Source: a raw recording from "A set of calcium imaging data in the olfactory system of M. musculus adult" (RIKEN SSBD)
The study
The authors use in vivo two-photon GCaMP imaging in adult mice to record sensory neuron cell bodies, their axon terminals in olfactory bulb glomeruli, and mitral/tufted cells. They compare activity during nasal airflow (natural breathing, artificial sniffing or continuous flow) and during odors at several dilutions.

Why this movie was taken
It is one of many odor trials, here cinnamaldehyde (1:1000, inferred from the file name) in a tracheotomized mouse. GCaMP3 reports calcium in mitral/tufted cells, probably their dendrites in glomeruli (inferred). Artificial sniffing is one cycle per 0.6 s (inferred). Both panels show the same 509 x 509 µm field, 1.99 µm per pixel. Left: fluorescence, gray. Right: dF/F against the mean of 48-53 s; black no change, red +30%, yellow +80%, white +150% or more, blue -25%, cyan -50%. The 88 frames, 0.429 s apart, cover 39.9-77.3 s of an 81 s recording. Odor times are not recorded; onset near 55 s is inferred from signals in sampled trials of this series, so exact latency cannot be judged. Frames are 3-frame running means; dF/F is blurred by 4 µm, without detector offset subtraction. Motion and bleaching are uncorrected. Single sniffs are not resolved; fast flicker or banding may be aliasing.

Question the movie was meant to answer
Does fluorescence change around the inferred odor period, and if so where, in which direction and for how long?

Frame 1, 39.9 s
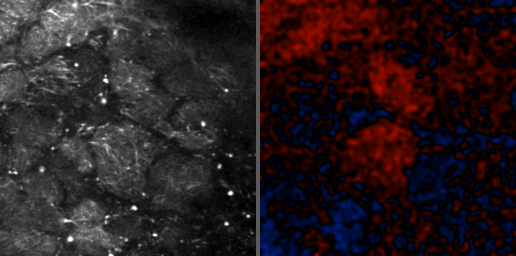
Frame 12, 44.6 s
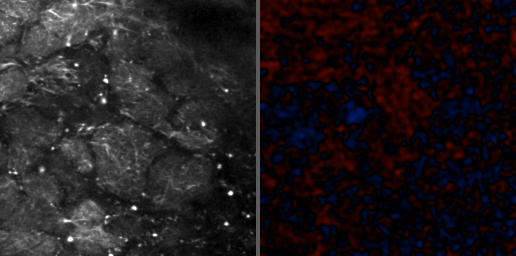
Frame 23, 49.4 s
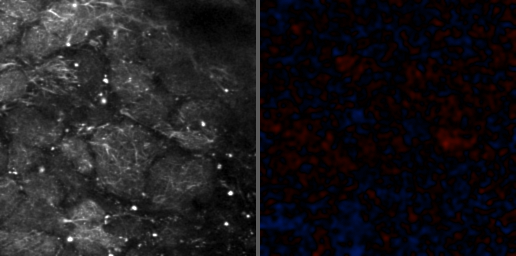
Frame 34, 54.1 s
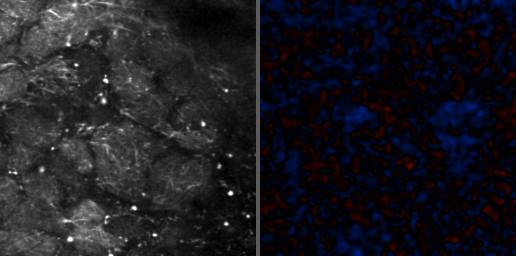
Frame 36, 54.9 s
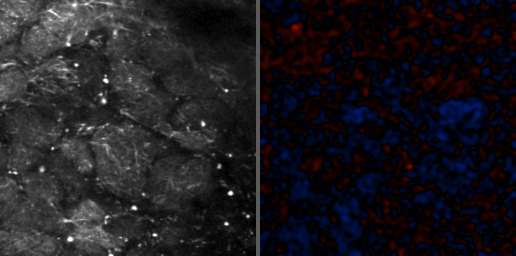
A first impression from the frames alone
The glomeruli that are raised together before the odor resemble the ones that fall below reference together as the odor response ends. Seen: at 39.9 s the edge group, the central tuft and its neighbour are raised by about 10-18%; the edge group and neighbour rise again near 42.9 s. At 67.8-68.7 s the expanse, the central tuft and the upper part of the neighbour go below reference within about a second. The match is partial, because the lower part of the neighbour is still raised at 68.7 s. Known: mitral/tufted cells have ongoing drive, part of it locked to airflow. Inference: these glomeruli may share an ongoing drive (airflow-sensitive receptor input or a common modulatory or inhibitory input) that odor withdrawal temporarily removes. Resting co-fluctuation might then predict which glomeruli undershoot. The notes treat the two events separately.

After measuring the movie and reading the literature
Pre-odor glomerulus pattern is mostly aliased sniffing
Glomeruli that seemed to brighten together before the odor did so in only one of three trials, mostly because a slow scan caught a breathing-rate rhythm at different moments, whereas the drop after the odor repeated in all three.

First, what could not be tested: airflow was never stopped in the recordings examined, the unaveraged frames and the period before 39.9 s are unavailable, and all three trials show one field of one animal. Neither the cause of the resting rhythm nor that of the undershoot is therefore shown.

The first reader's description of this movie is accurate. At 39.9 s the edge expanse, the neighbour's upper part and the central tuft are raised 12.5, 13.3 and 8.9%; at 68.7-69.6 s they average -31, -14 and -11%. The match is selective, since other glomeruli show one event without the other.

Repeats separate the two events. The undershoot occurs in 3 of 3 trials with nearly the same map (rank correlation 0.96-0.98). The joint early rise occurs in 1 of 3: the tuft is at -4.3 and -1.5% in the repeats, and only the edge is clearly raised each time. Frame-1 level does not predict undershoot in the repeats (rho -0.05, -0.13). The claim's direct test also fails: once the sniff alias and slow trend are removed, pairwise resting correlation predicts undershoot similarity in 0 of 3 trials (rho -0.03, -0.02, 0.12), although such short records could miss a weak effect.

Sampling and averaging could produce most of the early pattern. Pre-odor traces peak at 0.284 cycles per frame, where a 0.6 s sniff folds at this frame rate, and phase advances down the rows about as line scanning predicts. Frame 1 has 1.30-1.38 times the usual pixel noise, as expected at the edge of a running mean, so the rhythm is attenuated less there. A fit to frames 4-36 predicts the frame-1 map (r 0.79-0.85), and each trial's own fit beats the other trials' fits. Against this reading, the tuft keeps +5.1% in the main movie and the top-left glomerulus +11.9% in one repeat, unrelated frequencies reach r 0.62-0.68, and at frame 88 own fits win in 2 of 3. The negative edge-tuft correlation in raw traces is itself mostly alias and is not evidence either way.

What survives is modest: larger resting rhythm goes with deeper undershoot (rho -0.60, p 0.008), marginal without persisting glomeruli (p 0.085). The bottom glomerulus is an exception, and in the edge and neighbour the rhythm is near pre-odor size from 70.4 s.

Baseline sniff-locking is published (PMC7378796), as is its dependence on airflow in rats (PMC3027679). The source paper could not be opened. I judge the resemblance mainly a sampling and edge-averaging artefact (about 80%) beside a real, repeatable undershoot.

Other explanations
1. Resting co-fluctuation from a shared modulatory or inhibitory input predicts undershoot. Direct test, with alias and slow trend removed: across 171 glomerulus pairs, correlation versus undershoot similarity gives rho -0.03, -0.02, 0.12 (one-sided permutation p 0.62, 0.47, 0.10), 0 of 3; the E/N1/C triplet is at the 83rd, 25th and 87th percentile. The raw negative E-C correlation (-0.19, -0.63, -0.37) is itself largely alias: it becomes 0.35, -0.13, 0.31 once the alias is removed, so it must not be counted against the rival. About 14 s of smoothed data per trial cannot exclude weak covariance. Likelihood 0.07.
2. Shared airflow drive lost after odor. For: E, B, N1 and C have similar sniff phase after row correction (relative 0.02 to 0.10 cycles); rhythm amplitude correlates with undershoot (19 ROIs, rho -0.60, permutation p 0.008; partial on brightness -0.51). Against: -0.46, p 0.085 when strongly persisting glomeruli are dropped; B has the second largest rhythm (about 2.2) but falls only 2-4%; the rhythm in E and N1 has nearly its pre-odor size from 70.4 s (E 2.6 to 2.3, N1 2.2 to 2.3). Loss limited to 68-70 s cannot be tested. Likelihood 0.12.
3. Focus drift or bleaching. A 2.5-5% global decline contributes; the slow component at frame 1 correlates weakly with undershoot (rho -0.41, -0.38, -0.29), so part of the likeness may come from it. Axial drift cannot be excluded. Likelihood 0.1 as main cause.
4. Reference-window error would move early and late values the same way, so it cannot create opposite signs. Likelihood 0.02.

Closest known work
PMC7378796 (opened, passages read) is nearest: two-photon imaging of tufted and mitral cells with baseline sniff-locking in the absence of odor. Same: the resting rhythm. Differs: sniff-resolved; the passages read do not link baseline locking to a post-odor fall. Left as new: only the weak, marginal relation between rhythm size and undershoot.
PMC3027679 (opened, passages read): in rats, deodorized nasal airflow makes the majority of air-sensitive mitral/tufted cells respiration-locked. Differs: electrophysiology, no glomerular map or post-odor fall.
PMC3610170 (opened, passages read): mitral/tufted glomerular signals without odor and at odor offset depend on sniffing. Differs: reports increases with sniff bursts.
PMC3578271 (opened, passages read): OFF and inhibited responses in juxtaglomerular neurons. Differs: OFF is an increase, other cells.
PMC11908152 (opened, passages read): mitral/tufted glomeruli suppressed by odor. Differs: concentration dependence.

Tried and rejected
Needed but impossible here: airflow stopped or continuous, unaveraged frames, frames before 39.9 s, breathing trace, other fields or animals. In-plane motion: too small. Frame-1 level versus undershoot: no consistent relation; among undershooting ROIs only, rho -0.88 (n 8) in main but -0.22 and -0.20 in the repeats. Frame-1 residual after slow trend and alias versus undershoot: rho -0.01, -0.21, -0.19. Frame 8: largely follows the in-sample alias fit, r 0.70, 0.73, 0.44. My own earlier point that negative E-C correlation contradicts the claim: withdrawn, mostly alias. Replicated versus truncated edge averaging: not distinguished, either leaves frame 1 less averaged. ROIs were hand-placed ellipses and values decoded from display colours; two ROIs (dark corner, noisy spot) were dropped from later tests.

